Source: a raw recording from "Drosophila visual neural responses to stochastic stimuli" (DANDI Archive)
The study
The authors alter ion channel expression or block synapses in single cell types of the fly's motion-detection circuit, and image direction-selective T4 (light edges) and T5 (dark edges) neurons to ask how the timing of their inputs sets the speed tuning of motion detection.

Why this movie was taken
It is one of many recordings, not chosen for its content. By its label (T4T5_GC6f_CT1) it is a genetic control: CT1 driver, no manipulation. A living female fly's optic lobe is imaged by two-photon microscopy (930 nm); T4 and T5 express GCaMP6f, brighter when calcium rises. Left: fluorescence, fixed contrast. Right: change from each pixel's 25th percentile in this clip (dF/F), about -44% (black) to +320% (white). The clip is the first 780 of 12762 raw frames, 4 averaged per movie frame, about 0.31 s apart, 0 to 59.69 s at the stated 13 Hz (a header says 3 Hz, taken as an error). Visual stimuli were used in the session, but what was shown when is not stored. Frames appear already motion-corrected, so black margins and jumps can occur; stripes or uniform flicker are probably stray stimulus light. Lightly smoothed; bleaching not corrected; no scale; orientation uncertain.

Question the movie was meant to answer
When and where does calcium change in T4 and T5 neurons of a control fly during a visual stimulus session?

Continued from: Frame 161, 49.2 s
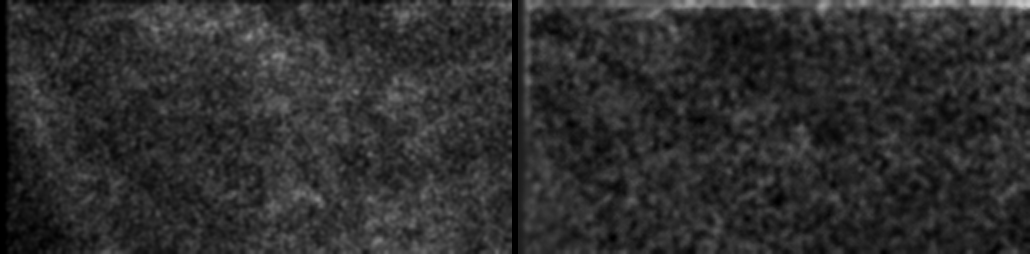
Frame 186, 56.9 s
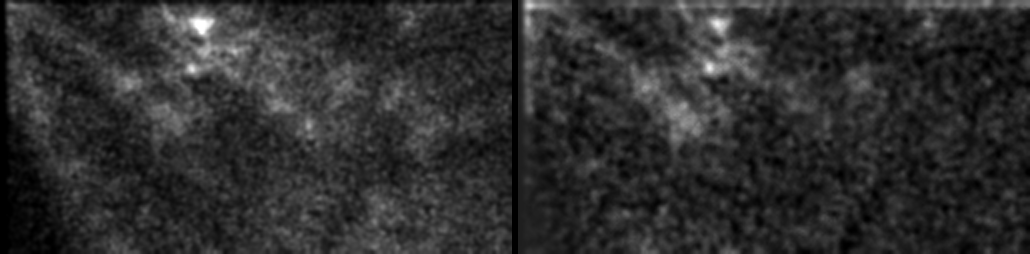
T4/T5 neurons become locally active again from about 52 s, after a quiet spell, with calcium signals at successive, well-separated sites. The background is low and steady throughout, so the display is probably dark and these rises are not stray light. A patch of the upper band at 52.0 s and a looser group beyond its inner end at 52.3 s come first. A compact branched cluster at the lower field edge appears at 52.6 s, is strongest at 52.9 s and fades by 54.5 s. At 53.5 s a patch of the outer curved band rises for one frame, together with a thin oblique process like that at 34.8 s; their joint rise supports a real fibre linked to this region.

From 54.2 s a different group, farther up and inward from the upper band, is raised in nearly the same place, with dips, until 55.7 s, suggesting repeated drive. It is weak by 56.9 s.

The upper-margin cluster builds from 53.8 s, clearly raised in dF/F by 54.5 s, dips at 56.0 s and holds two bright spots at 56.9 s, while a broader patch rises between the upper and outer bands. Such joint activation recalls 34.5 s and could reflect dendrites and terminals serving similar visual space. Drive has probably moved between groups of columns, though separate local stimuli would look the same and focus may add to the newest rise.

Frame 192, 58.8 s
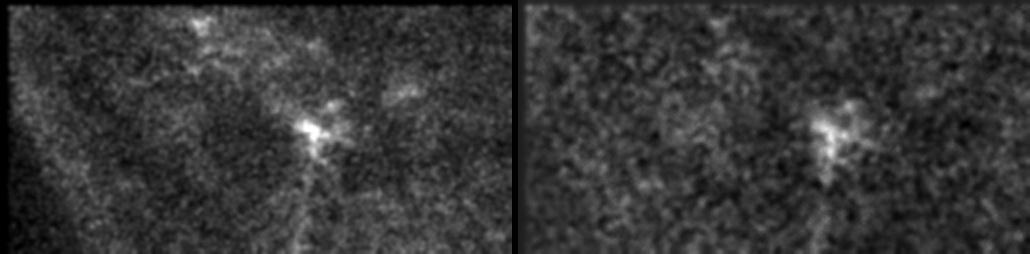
T4/T5 calcium passes from one group of processes to another, in one of the clearest handovers so far. The upper-margin cluster and the patch between the upper and outer bands peak around 57.2 s, then fade gradually. By 58.8 s the cluster keeps about a third of its peak rise and the patch about half. That fall is slower than GCaMP6f decay alone, so drive is probably waning rather than ending at once, and real activity at 56.9 s is more likely than focus alone.

Before they fade, a compact branched arbor at the lower end of the upper band brightens, faintly at 57.2 s and strongly at 57.5 s. It is strongest around 58.2 s and remains raised at 58.8 s. Holding its shape and place for over a second, it probably receives sustained or repeated drive. This is the site that held its calcium from 32.9 to 33.8 s, again alongside the upper-margin cluster.

A thin process below the arbor is raised with it, more weakly, and declines slowly from 58.2 s. It could be the same neuron's axon or neurite carrying calcium, though a fibre in focus would look similar. Stray light starts to rise again at about 57.5 s, so a brightening display is probably moving over these columns; separate local stimuli remain possible.

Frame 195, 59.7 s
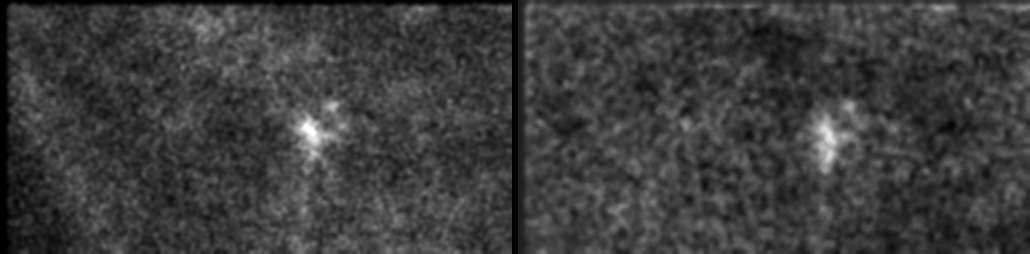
A single T4/T5 arbor at the lower end of the upper band keeps its calcium raised to the end of the clip, while most other labelled cells stay near baseline. Once stray light is allowed for, its rise settles at about 70% of the 58.2 s peak and holds level from 59.1 to 59.7 s. Its slightly stronger look in dF/F at 59.7 s comes from the climbing background. Its core and the small spot beside it have held their places since about 57.5 s. Over two seconds is several GCaMP6f decay times, so calcium probably keeps entering through sustained or repeated drive; one brief pulse would have faded further.

The thin process below fades gradually to less than half of its 58.2 s rise. Its decline is smoother than a sudden loss of focus would be, but does not show whether it belongs to the arbor. The upper-margin cluster is now close to baseline, the end of its earlier fade.

The stray light has reached well over half of its earlier plateau by 59.7 s, in unlabelled space too, so the display is probably brightening. That makes the bands look blurred and the upper band look darker than its surroundings in dF/F. Continuing motion over these columns is likely, but which stimulus drives them is unknown.

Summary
T4 and T5 dendrites, in the medulla and lobula respectively, compare columnar inputs of different speed. From other work, preferred-direction motion depolarises these cells, calcium enters and GCaMP6f brightens; T4 prefers moving light edges and T5 dark ones (PMC7069908). CT1, which normally inhibits both dendrite types, should be intact in this control.

Most cells stayed near resting calcium, with brief local responses in between. Activity ran along the inner band at 11.7–13.2 s and again at 24.6–25.2 s, and in the opposite order at 46.5–47.7 s. Broader activity from about 28 s became a branched response at 32.6–34.2 s and peaked at 34.5 s, when two separate neuropil regions rose together; it was over by about 37 s. A slow local rise came at 41–45 s. Activity returned from 52 s, and one arbor stayed raised from 57.5 s to the end.

The whole field also brightened and dimmed, about equally in unlabelled space: up at about 8–14 s, steady to 21 s, down by 25.5 s, up again at about 34–38 s, down at 46–50.5 s and rising from 57.5 s. This is stray light, probably from the display. It hazes the bands and makes the strongly labelled upper band look dark in dF/F although it stays mostly at or above baseline. Brain movement and focus still blur some rise and fall times.

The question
The movie answers this in good part. The strongest responses come while the stray light is rising (11.7–13.2, 34.2–35.4 and 57.5–59.7 s) or falling (24.6–25.2 and 46.5–47.7 s). The bright plateaus are nearly silent, except for the slow rise at 41–45 s. Cells were also active while the background was dark, at 28–33 and 52–57 s. Two other control flies show the same cycle of stray light, and both respond strongly within about half a second of 12.6, 34.5 and 46.8 s; one also does so at 24.9 s. Shared timing makes a common stimulus much more likely than movement or chance.

The sites are compact groups of processes on the inner band, at the upper margin and at the lower end of the upper band, and, at 34.5 s, the outer curved band. Afterwards the outer band's signal falls by about a third to a half every 0.3 s, as calcium clearance with this kind of sensor should.

Direction, speed and edge polarity remain untied to any response, because the stray light shows brightness but not pattern. T4 cannot be separated from T5, nor dendrites from terminals. One control clip cannot test the effect of input timing.

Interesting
1. The same sites respond in repeated cycles. The upper-margin cluster is active at 8.3–9.2, 32.3–33.8 and 56.3–57.8 s, and the arbor beside it at 32.6–34.5 s and from 57.5 s, with a faint rise at 9.2 s. The intervals are about 24 s, close to the stray light's cycle. I am fairly sure of the repeat, less of the stimulus. Recover the display log and align responses to it.

2. Activity crossed the inner band one way at 11.7–13.2 and 24.6–25.2 s and the other way at 46.5–47.4 s. Edges moving in opposite directions would do this. The order is fairly secure, the cause a guess. Show single edges in known directions and map the order of sites.

3. Two separate regions rose together at 34.5 s. They could be dendrites and terminals of the same cells, or different columns driven at once. The joint rise is secure; the link is a guess. Label single cells, or T4 and T5 separately, and image both regions.

